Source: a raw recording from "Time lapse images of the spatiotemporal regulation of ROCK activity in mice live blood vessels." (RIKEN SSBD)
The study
Subcutaneous arterioles of living mice were filmed by two-photon microscopy before and after focal laser ablation, used as a model of vasospasm, with sensors for ROCK, ERK, PKA or calcium.

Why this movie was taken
It is one of several calcium recordings with ablation; no drug is listed. Tagln-Cre switches on R-GECO1 (calcium) and hyBRET-ERK in smooth muscle. Top: magenta, R-GECO1 (outside muscle perhaps tdKeima or autofluorescence); green, reference (hyBRET-ERK plus collagen-like fibres). Channel identities are inferred. Bottom: magenta/green ratio over baseline, blue 0.5, cyan 1, green 1.5, yellow 2, red 2.5; higher means more calcium, but unreliable in burned tissue and flowing blood. One optical plane, 179 x 89 µm, 135 frames, 1.13 s apart, 0 to 152 s. Frames 1-25 are baseline; 26-35 are black, with ablation inferred in this pause; imaging resumes at frame 36 (40 s). Saved target: 38% across, 36% down. Frames average two raw frames, without motion or focus correction, so small shifts may be artefacts.

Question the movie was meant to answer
Do smooth muscle calcium and vessel shape change after focal ablation, and if so where and when?

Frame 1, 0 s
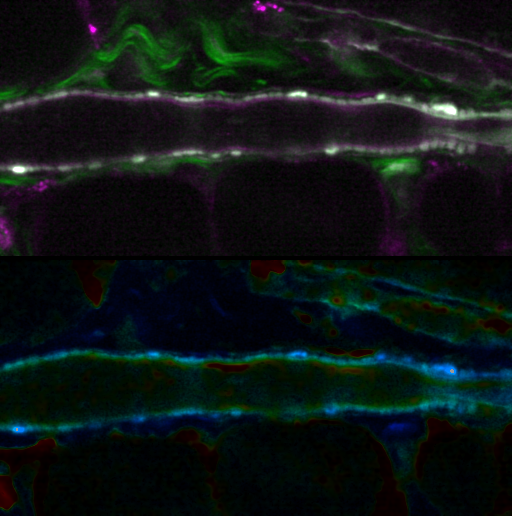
This is a subcutaneous arteriole cut lengthwise, its smooth muscle cells wrapped around the lumen so that each wall appears as a row of small cell cross-sections. Tagln-Cre drives R-GECO1 and hyBRET-ERK in these cells, and the brightest beads are probably thicker cell bodies or strong expressers. Wavy collagen-like bundles flank one wall. The large, dark, rounded profiles along the other are probably adipocytes, and a thinner-walled vessel seems to run nearby.

In arterioles generally, calcium entering smooth muscle or released from its stores activates myosin light-chain kinase through calmodulin. The cells shorten around the circumference and narrow the lumen, while ROCK can sustain force by restraining myosin phosphatase. Ablation, aimed at the collagen-side wall, will test whether local injury raises calcium, whether the signal spreads to neighbouring cells, and whether the vessel then constricts.

For now the muscle appears to be at rest: both walls are continuous, their R-GECO1 ratio is near or slightly below 1, and no cell or segment stands out with high calcium. The lumen is open, about 16-20 µm between wall cell centres from the target to the taper and 22-25 µm on the side opposite the taper. Its taper at one end, where banded muscle comes into view, may be the vessel leaving the optical plane rather than constriction; a single plane cannot separate these.

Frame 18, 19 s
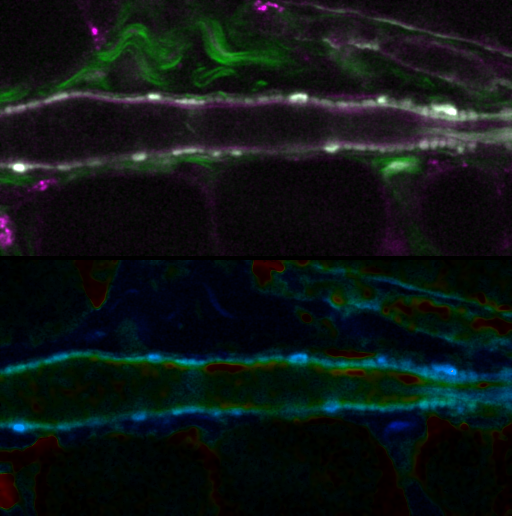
The arteriole narrows slightly before any injury, without a matching calcium rise. Both walls move inward by about 1 µm each, taking roughly a tenth off the lumen width, while the neighbouring collagen bundles stay almost still. That argues against simple sideways drift of the tissue. The change builds gradually and holds to 19 s, and individual muscle cross-sections look a little more distinct.

Resting arterioles often vary their tone, so this may be a mild, spontaneous contraction. If so, the calcium change behind it may be too small for R-GECO1 to resolve, or force may be adjusted through calcium sensitivity, though ROCK is not measured here. A small focus shift away from the vessel's midline would also bring the two walls closer together.

The muscle's R-GECO1 ratio stays near or below baseline along both walls, with no wave or lasting hotspot. Any constriction after ablation must therefore be judged against this drifting baseline.

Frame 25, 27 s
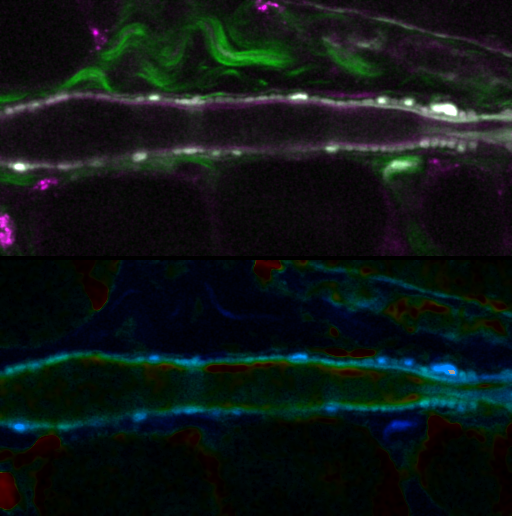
The arteriole holds its tone up to the last baseline frame, with no calcium event in its muscle. The lumen stays about as wide as at 19 s along its whole length, and the R-GECO1 ratio in both walls remains near or below 1. The tiny high-ratio spot in the brightest cell cluster near the taper is probably detector saturation, since the surrounding muscle does not follow it.

What changes is mostly which slice of tissue is in view. Over the last few seconds another bright cell profile emerges on the collagen-side wall near the taper, the collagen bundles take on different outlines, and the neighbouring vessel's walls fade. Such changes across separate structures fit a slow focus drift better than cells moving or switching on. Yet the drift comes mainly after the narrowing: the lumen lost its 8% or so by about 19 s, while the collagen largely kept its outlines, and it does not narrow further as they change. A mild spontaneous rise in tone therefore remains the better reading of that narrowing, with calcium too small to resolve. The pre-injury reference is an open vessel with quiet calcium, but a plane that is not quite fixed.

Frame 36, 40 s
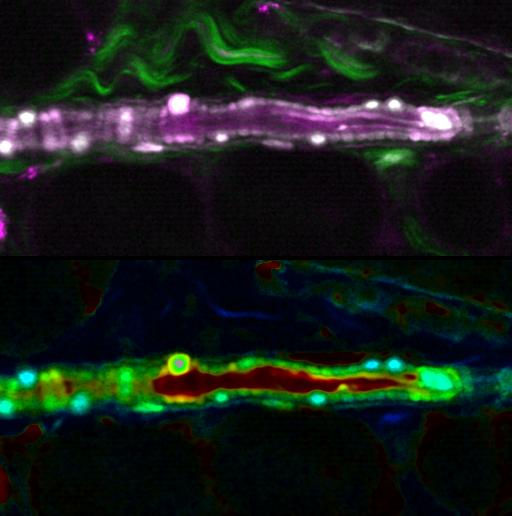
Calcium has risen along the arteriole's muscle, and the vessel has constricted strongly during the imaging gap. The R-GECO1 ratio in both walls climbs from about 0.8-1 to about 1.4-1.6, and to about 2 in muscle facing the target. The rise reaches the taper about 90 µm away and, the other way, the edge of the view at about 60 µm, far beyond a focal burn. Wall-to-wall width falls by about 35-45% from target to taper, and by at least as much on the other side. The vessel also slides 3-5 µm away from the taper, more than the collagen, and adipocyte-side tissue is drawn in by more than 2 µm, so focus drift alone cannot explain this.

Injured cells probably take in calcium through torn membranes, while depolarisation through gap junctions or released ATP recruits their neighbours. In rat mesenteric arteries, gap junctions can carry smooth muscle calcium waves at about 3 mm/s (PMC6169741), fast enough to cover this view within the pause. The spread itself was not filmed. A saturated, rounded body at the target is probably a damaged cell or burn product.

Away from the taper, muscle bands now cross the vessel, suggesting a nearly closed lumen, a plane grazing its wall, or both. The very high ratio inside the remaining lumen lacks matching reference signal, so it cannot be read as muscle calcium.

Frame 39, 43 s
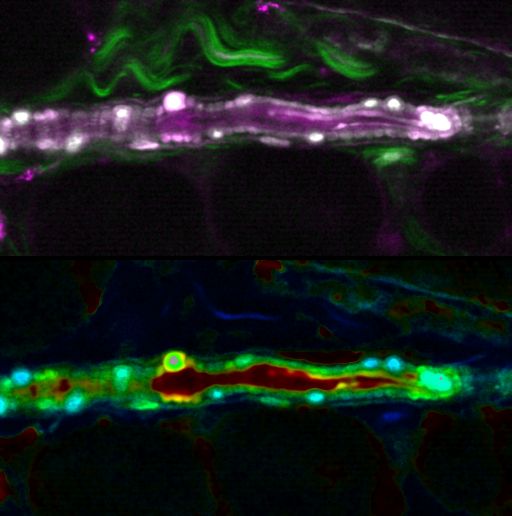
Calcium stays high in the muscle beside the target but starts to ease elsewhere. The circular bands on the side opposite the taper fall most, their R-GECO1 ratio slipping from about 1.4-1.5 to 1.2-1.3 within 3 s; toward the taper the fall is smaller, less than 0.1 over most of the wall. Pumps returning calcium to the stores and out of the cells probably begin to outpace entry there, while the injured segment keeps leaking. A shift of the bands through the focal plane could add to their drop.

The wall also slides lengthwise, away from the taper: cells at and beyond the target move about 1.8-2 µm, those near the taper less than 1 µm, and most nearby collagen hardly moves. This graded motion means the wall is stretching slightly between them, unlike whole-field drift. Contraction beyond the view is probably pulling on it, although tissue settling after the burn is possible. Width changes little, so most narrowing happened before imaging resumed; constriction persists even as calcium softens.

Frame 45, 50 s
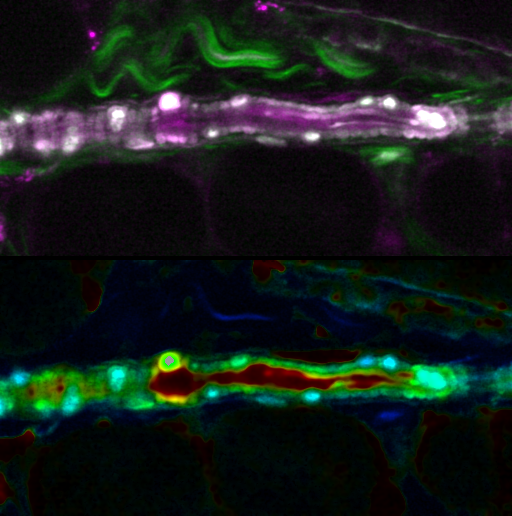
Calcium continues to ease, and the fall now extends toward the taper, while the muscle facing the target keeps a high R-GECO1 ratio of about 2 or more. Along the wall between target and taper, and in the cluster at the taper, the ratio slips modestly toward or below 1.5. Extrusion and store refilling probably exceed entry there, while cells next to the burn may still leak. The banded muscle on the other side stays patchy, and its profiles change outline as a different slice comes into view, so its decline is less certain.

The constriction holds with little further change in width, so tone outlasts this partial calcium fall. Residual calcium, or slow dephosphorylation of myosin, could sustain it.

The wall slides another 1.2-1.8 µm away from the taper, again with little collagen movement. Muscle at the far edge of view moves only about 0.8 µm, so the segment between it and the target seems to shorten slightly. This weakens my idea of a pull from beyond the view.

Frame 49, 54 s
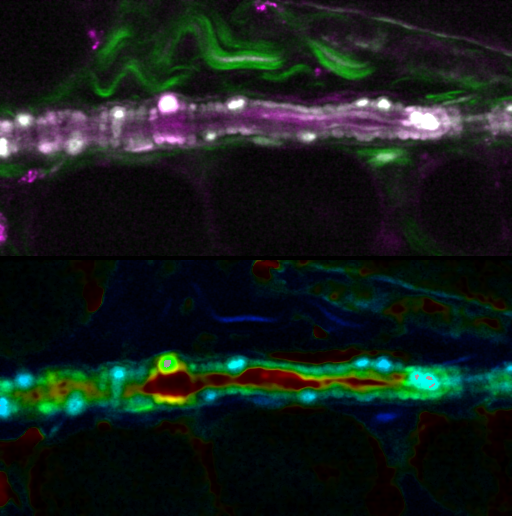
The arteriole wall is now shortening along its length, drawing in toward the burn from both sides. Muscle near the taper moves 2-2.6 µm toward the target and wall cells closer to it about 1 µm. At the far edge, collagen-side muscle moves about 1.5 µm the other way, also toward the target. The tissue beside the vessel is dragged along: collagen near the taper and beyond the far side each move 0.7-1.4 µm toward the burn, in opposite directions, so this is not whole-field drift. It corrects my earlier idea of a pull from beyond the view. Ring-like muscle mainly narrows a vessel, so the lengthwise shortening probably reflects shrinkage of burned wall, or contraction of obliquely arranged cells. The muscle profiles opposite the collagen side look more scalloped, as if crowding together.

Calcium keeps easing away from the burn: the R-GECO1 ratio along much of both walls drops between 1 and 1.5, while muscle facing the target stays near 2. The lumen does not reopen, so constriction still outlasts the calcium fall.

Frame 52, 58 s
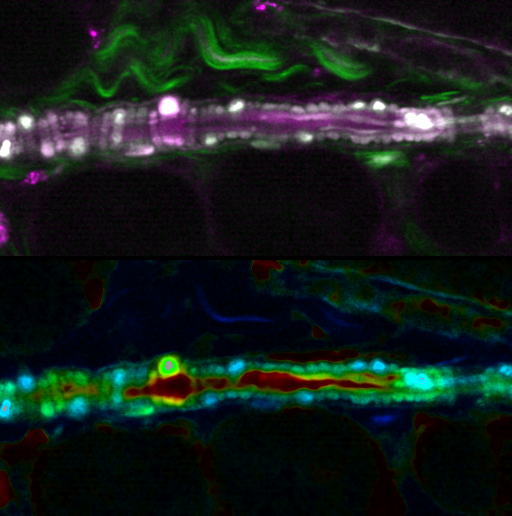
The arteriole keeps shortening toward the burn, now mainly from the taper side, while calcium away from the burn goes on falling slowly. The taper cluster moves about 2 µm toward the target, the wall cells before it about 1.4-1.8 µm, and muscle just beyond the taper follows. A bright wall cell about 24 µm from the target hardly moves lengthwise, so most compression lies between them, not at the burn. This weakens my idea that shrinking burned wall drives the shortening; contraction of obliquely arranged cells, or recoil of a wall held under tension, fits better. Muscle profiles along that stretch look more distinct and bulging, as expected if cells crowd together. On the other side the banded muscle moves 1 µm or less, with nearby perivascular material, so local shortening there is unproven.

The vessel also shifts bodily toward the adipocytes by about 1 µm, and the tissue on that side moves with it. The lumen stays narrowed. The R-GECO1 ratio is still about 1.7-1.9 opposite the burn and has slipped to about 1.0-1.2 in most other muscle, so tone persists while its calcium drive recedes.

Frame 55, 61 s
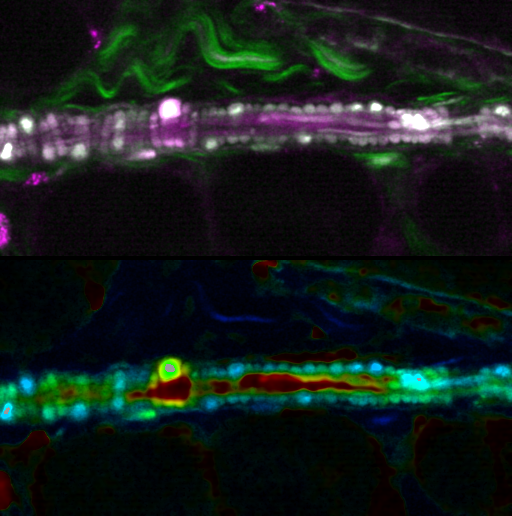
The arteriole keeps shortening from the taper side while calcium and width hold nearly steady. Over about 3 s the taper cluster slides a further 1.2-1.4 µm toward the target and muscle beyond it follows by a similar amount, while wall cells in front of the cluster move 0.6-1 µm. The bright cell about 24 µm from the target again stays almost still. Compression therefore remains spread along the wall between that cell and the taper, which supports contraction or elastic recoil there over shrinkage at the burn. Along this stretch the muscle cross-sections form an even more distinct row of rounded beads, as expected of crowded, shortened cells.

Both walls of the burned and neighbouring segments shift about 1 µm more toward the adipocytes. Tissue on that side follows by less and the collagen bundles not at all, so the vessel is moving within its bed; as the two walls move together, this is not dilation.

The R-GECO1 ratio stays near 1.8 opposite the burn and about 1-1.2 elsewhere, with no new wave. Tone thus persists on a modest residual calcium level, perhaps helped by calcium sensitisation, which this movie does not measure.

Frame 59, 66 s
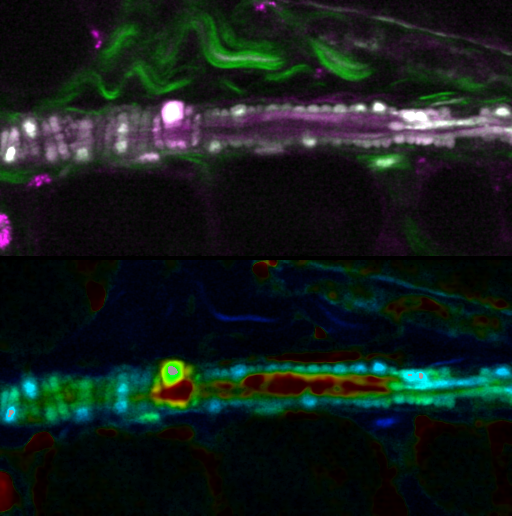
The arteriole's lengthwise shortening has paused, and the vessel stays constricted. Muscle from the far edge to just before the taper moves about 1 µm toward the taper almost as a unit. The distance from the cell about 24 µm from the target to the bright cell before the taper no longer shrinks. Perivascular material moves the same way by about 0.7-2 µm, so passive settling is more likely than active re-extension.

The banded muscle now shows complete strips running across the vessel. These are circular cells, whose shortening would narrow the lumen. They appear as the high ratio between them fades, and the taper cluster breaks into elongated profiles at the same time. The collagen keeps its outlines throughout, so the vessel has probably settled or rolled slightly within its bed, bringing another part of its wall into the plane.

The R-GECO1 ratio stays near 1.8 in muscle facing the burn and about 0.9-1.2 along the rest of the walls, falling only a few hundredths where it falls at all. Wall-to-wall width hardly changes, so sustained tone still fits, without a new calcium wave.

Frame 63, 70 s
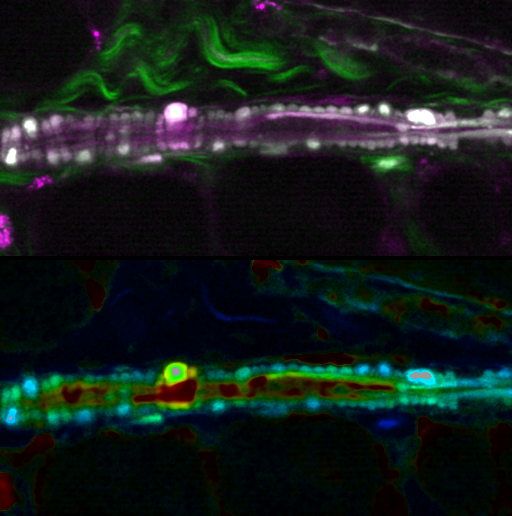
The arteriole keeps its tone, but the stretch beside the burn, opposite the taper, begins to change. Its muscle strips thin and fade from about 68 s, and by 70 s two rows of cell cross-sections stand out with a dim, hazy gap between them. The two walls there have parted by only 1-2 µm. Collagen outlines shift a little between 68 and 70 s, so the plane may have moved slightly, but early relaxation that carries the near wall out of the plane would look the same. Whether this lumen had been nearly closed since 40 s, or was merely grazed by the plane, is not settled.

The earlier lengthwise shortening partly reverses: the taper cells move 1-2 µm away from the burn, target muscle about 1.2 µm and far-edge cells less than 0.4 µm. Most collagen moves less, so this may be elastic recoil or slight relaxation, although drift could contribute.

Muscle calcium stays mostly at 1-1.2, and higher at the burn. The high ratio inside the lumen is not muscle calcium. A lining along the inner wall, perhaps endothelium or elastic lamina, also becomes clearer.

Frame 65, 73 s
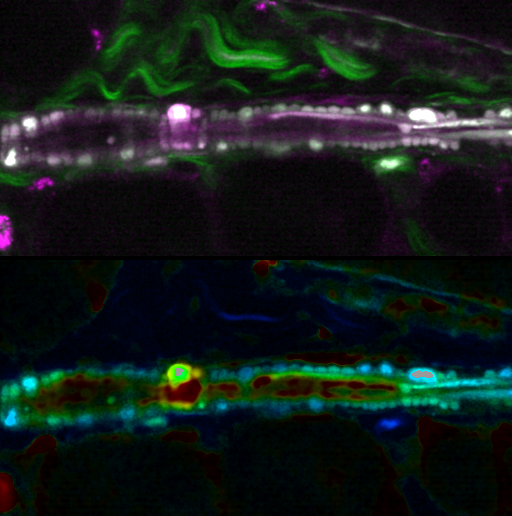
The arteriole opposite the taper opens abruptly, while the burn stays the tightest segment. About 30-40 µm from the target, the walls part from roughly 12-13 to 14-16 µm between cell centres, mostly in the last second or so. The muscle strips leave the interior and the haze that filled it falls by half or more. At the burn the walls stay near 11 µm, and toward the taper they widen by less than about 1 µm. The collagen bundles beside this stretch look as they did between 63 and 71 s, so a focus change does not explain the opening. The vessel itself is dilating; because the plane probably cuts it off its midline, the apparent step exaggerates the true one.

A vessel held shut by tone can reopen suddenly once wall tension falls below the pressure inside; arterioles in general have such a closing threshold (PMC12941644). Returning blood would also clear the haze, though flow is not measured. The R-GECO1 ratio stays about 0.9-1.3 in most muscle and near 1.8 facing the burn, so no calcium fall triggers the widening; muscle force is lagging calcium.

The burned wall and tissue beside it shift about 1 µm toward the taper. A small rounded body within the lumen hardly moves between 71 and 73 s; it could be a stalled blood cell or a piece of wall.

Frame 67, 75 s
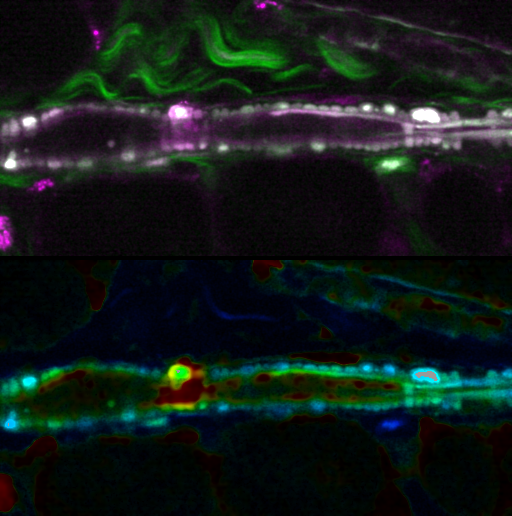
The arteriole is widening and lengthening on either side of the burn, while the burned ring stays narrow. About 30-35 µm away, opposite the taper, the walls bow outward from about 16 to 19-20 µm between cell centres; toward the taper they gain about 1-1.8 µm. The burned segment stays near 11 µm, so it forms a waist. Muscle profiles flatten where the wall bows out, as relaxation under blood pressure would produce. Most of this gain comes by about 73 s, while the collagen outlines shift only a little, so it continues the real reopening. The outlines change somewhat more toward 75 s, so a small plane shift may add to the last part.

The wall stretches along its length by a graded amount: cells near the target move about 0.3 µm toward the taper and the taper cells about 1.1-1.4 µm, while most collagen moves less. That supports elastic recoil or partial relaxation.

The R-GECO1 ratio stays about 1-1.2 in most muscle and near 1.8 facing the burn, showing no abrupt calcium fall to match the widening. The small lumen body moves no more than about 1 µm, with the nearby wall, so attachment to it now seems likelier than a free blood cell.

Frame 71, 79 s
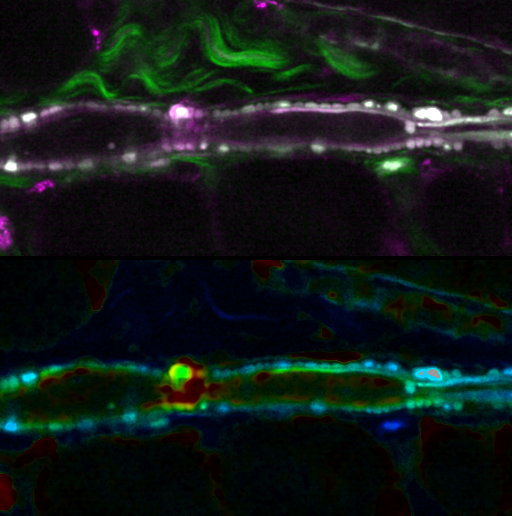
The arteriole keeps relaxing on both sides of the burn, now more gradually. Between cell centres, the bowed stretch opposite the taper gains about 1 µm, to nearly 21 µm, and the far edge about 2 µm. Between burn and taper the walls part by about 1-2 µm, except close to the burn, where they hardly move. Both walls move outward gradually while the main collagen bundles largely keep their outlines, so this is real dilation. Focus may still contribute near the taper, where haze and a wall strand leave the lumen.

The burned ring stays near 12 µm, and muscle facing the burn remains near 1.8 in R-GECO1 ratio. Persistent calcium entry may hold it contracted, though heat-stiffened wall would look the same. Elsewhere muscle sits near 1-1.25, drifting toward 1 around the taper. Recovered calcium should let myosin phosphatase gain on the kinase, so dilation may simply lag the earlier calcium fall.

The taper cells move another 0.7-1.3 µm away from the burn, and those at the target less, so lengthwise recoil continues too.

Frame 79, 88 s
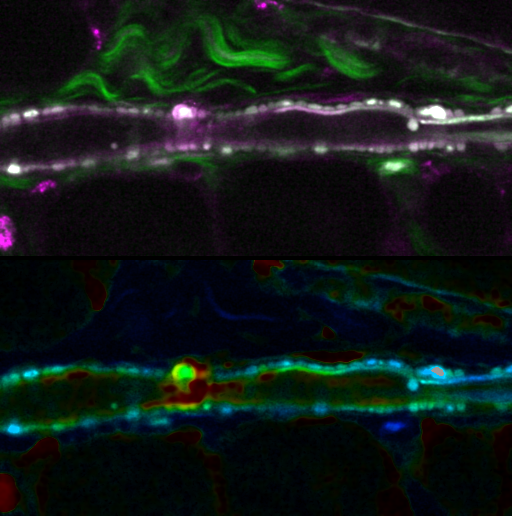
The arteriole's relaxation becomes uneven, while the burned ring stays near 12 µm. The stretch opposite the taper gives back 1-1.5 µm of its bulge, but the far edge gains about 1.7 µm. Close to the burn on the taper side the walls draw in by about 1 µm, whereas just before the taper they part by at least 1.5 µm. Midway between, the collagen-side muscle and its inner lining buckle into the lumen together by about 1 µm, and the outline becomes undulating. As collagen outlines hold, the wall itself is changing shape: it is probably slack there, from its lengthwise shortening, from lower pressure inside, or from renewed local tone.

Lengthwise recoil goes on: the taper cluster moves about 2 µm further from the burn, and wall cells and the lumen body about 1 µm in the same direction, with nearby tissue moving less.

Most muscle now sits near an R-GECO1 ratio of 0.9-1.1, still some 10-20% above its own pre-injury level. The burned segment remains at about 1.7. Calcium has therefore largely, but not fully, recovered outside the burn; sustained entry, or wall fixed by heat, could explain why the ring's narrowing persists.

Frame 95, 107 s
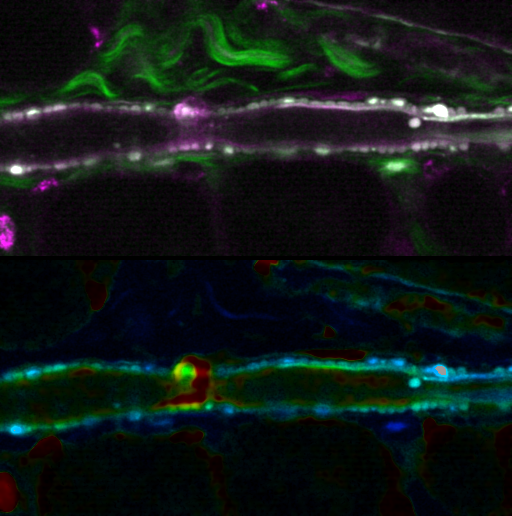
The arteriole first narrows again beside the burn, then relaxes. From 88 to about 99 s the walls nearest the burn on both sides draw in by 1-2.5 µm, and midway to the taper the collagen-side wall stays buckled into the lumen. Between 99 and 103 s they spring back: the stretch opposite the taper returns from about 14 to 16-17 µm near the burn and from 18 to 19.5 µm further out, while the taper-side stretch goes from 11 to 14 µm and its wall flattens. Collagen outlines hold until about 102 s, so this dip and recovery probably happened in the vessel. A brief return of tone or a fall in pressure could each cause it; the R-GECO1 ratio shows no clear matching rise. The buckling runs along the vessel, so it fits a wall slackened lengthwise, then pulled straight as it refills.

The burned ring stays at 12-13 µm. Most muscle now has a ratio near or slightly below 1, within about 15% of its pre-injury level, so calcium drives little extra tone there. Muscle facing the burn stays at about 1.7. The rounded body at the target dims abruptly around 103 s as the collagen outlines jump, so this is probably a focus change rather than calcium recovery. The persistent ring suggests calcium entry or heat-fixed wall.

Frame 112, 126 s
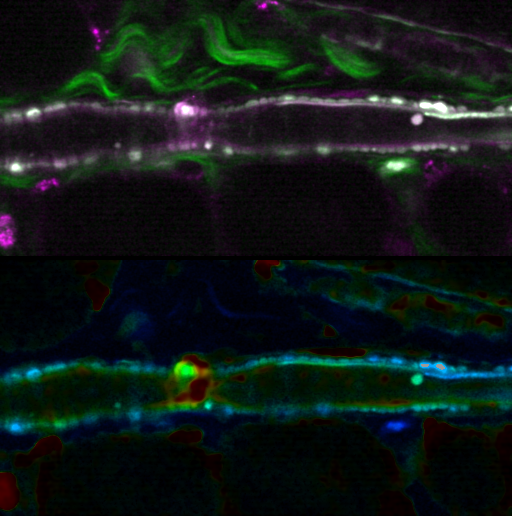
The arteriole goes on relaxing slowly: its muscle calcium is back near baseline and the stretch between burn and taper widens by another 1-1.5 µm, but the burned ring is still only about 12 µm across. At the taper, the collagen-side cells move outward by about 1 µm, separating the fused bright cluster into two profiles; focus could help to separate them. The far edge narrows by up to 1 µm, partly with nearby tissue, so this is not clear constriction.

Most muscle stays near or slightly below an R-GECO1 ratio of 1. Muscle facing the burn has come down to about 1.6, from about 2 at 40 s, so its calcium signal is declining, but far more slowly than elsewhere. One rounded profile just inside the wall at the taper rises from about 1 to 1.3 between 110 and 121 s and then eases to about 1.2, while its neighbours do not follow. It could be a brief local calcium rise in a single cell, or a different slice through it; either way, no wave spreads.

A faint patch emerging among the collagen bundles from about 119 s is probably another structure entering the plane.

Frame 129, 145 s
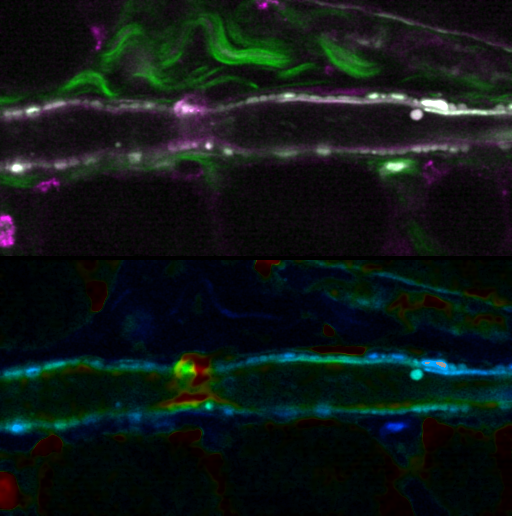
The arteriole continues its recovery on either side of the burn, while the burned ring stays at about 13 µm. Between burn and taper, the collagen-side muscle moves outward gradually, adding about 1-2 µm to the spacing between cell centres. The stretch opposite the taper gains about 1 µm. Muscle profiles flatten and the main collagen bundles stay put, so slow relaxation under pressure fits.

The R-GECO1 ratio stays near 1 or slightly below in most muscle. At the burn it is still about 1.6 in the facing wall, easing very slowly, though it is unreliable there. The high-ratio haze across the ring's lumen thins and the rounded target body dims; a plane shift could cause part of this. The persistent waist still fits either sustained calcium entry or heat-fixed wall.

Faint, wispy signal flickers inside the lumen just past the ring, on the taper side, where the lumen elsewhere is dark. It changes shape from frame to frame; blood cells or a small platelet clump in disturbed flow could look like this, but nothing here identifies it.

The rounded profile at the taper moves about 1.5 µm outward and its ratio eases slightly, which makes a lasting calcium signal in that cell less likely.

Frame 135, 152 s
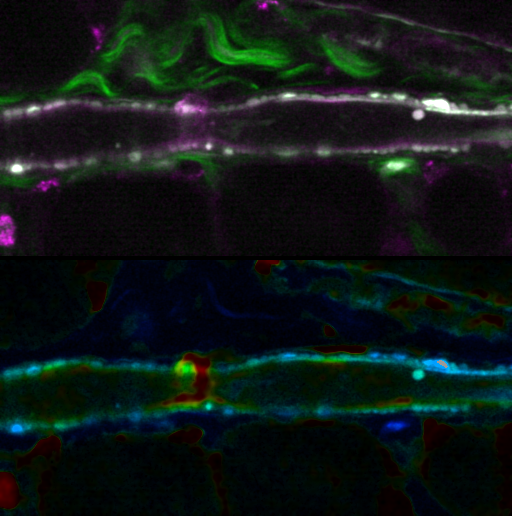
The arteriole has reached a near-steady state: the muscle on either side of the burn holds its width and stays near an R-GECO1 ratio of 1, while the burned ring remains a waist of about 13 µm. Relaxation is complete between burn and taper, where the walls are back within about 2 µm of their pre-injury spacing, but the stretch opposite the taper is still some 3 µm, or 10-15%, narrower than at 27 s. The taper cells shift only about 0.5 µm further from the burn, too little to separate residual recoil from settling.

The high-ratio haze across the ring's lumen is joined again by 151-152 s without any change in width, so its comings and goings are no guide to muscle calcium. Wispy signal still flickers in the lumen just past the ring.

Across the movie, calcium and narrowing appeared together after ablation well beyond the target. Calcium fell first, halving by about 54-61 s, and the flanks reopened later, half-way by about 72-78 s. The injured segment stayed clearly narrow. Persistent calcium entry, calcium-sensitised contraction or heat-fixed wall could each hold it; this recording cannot distinguish them.

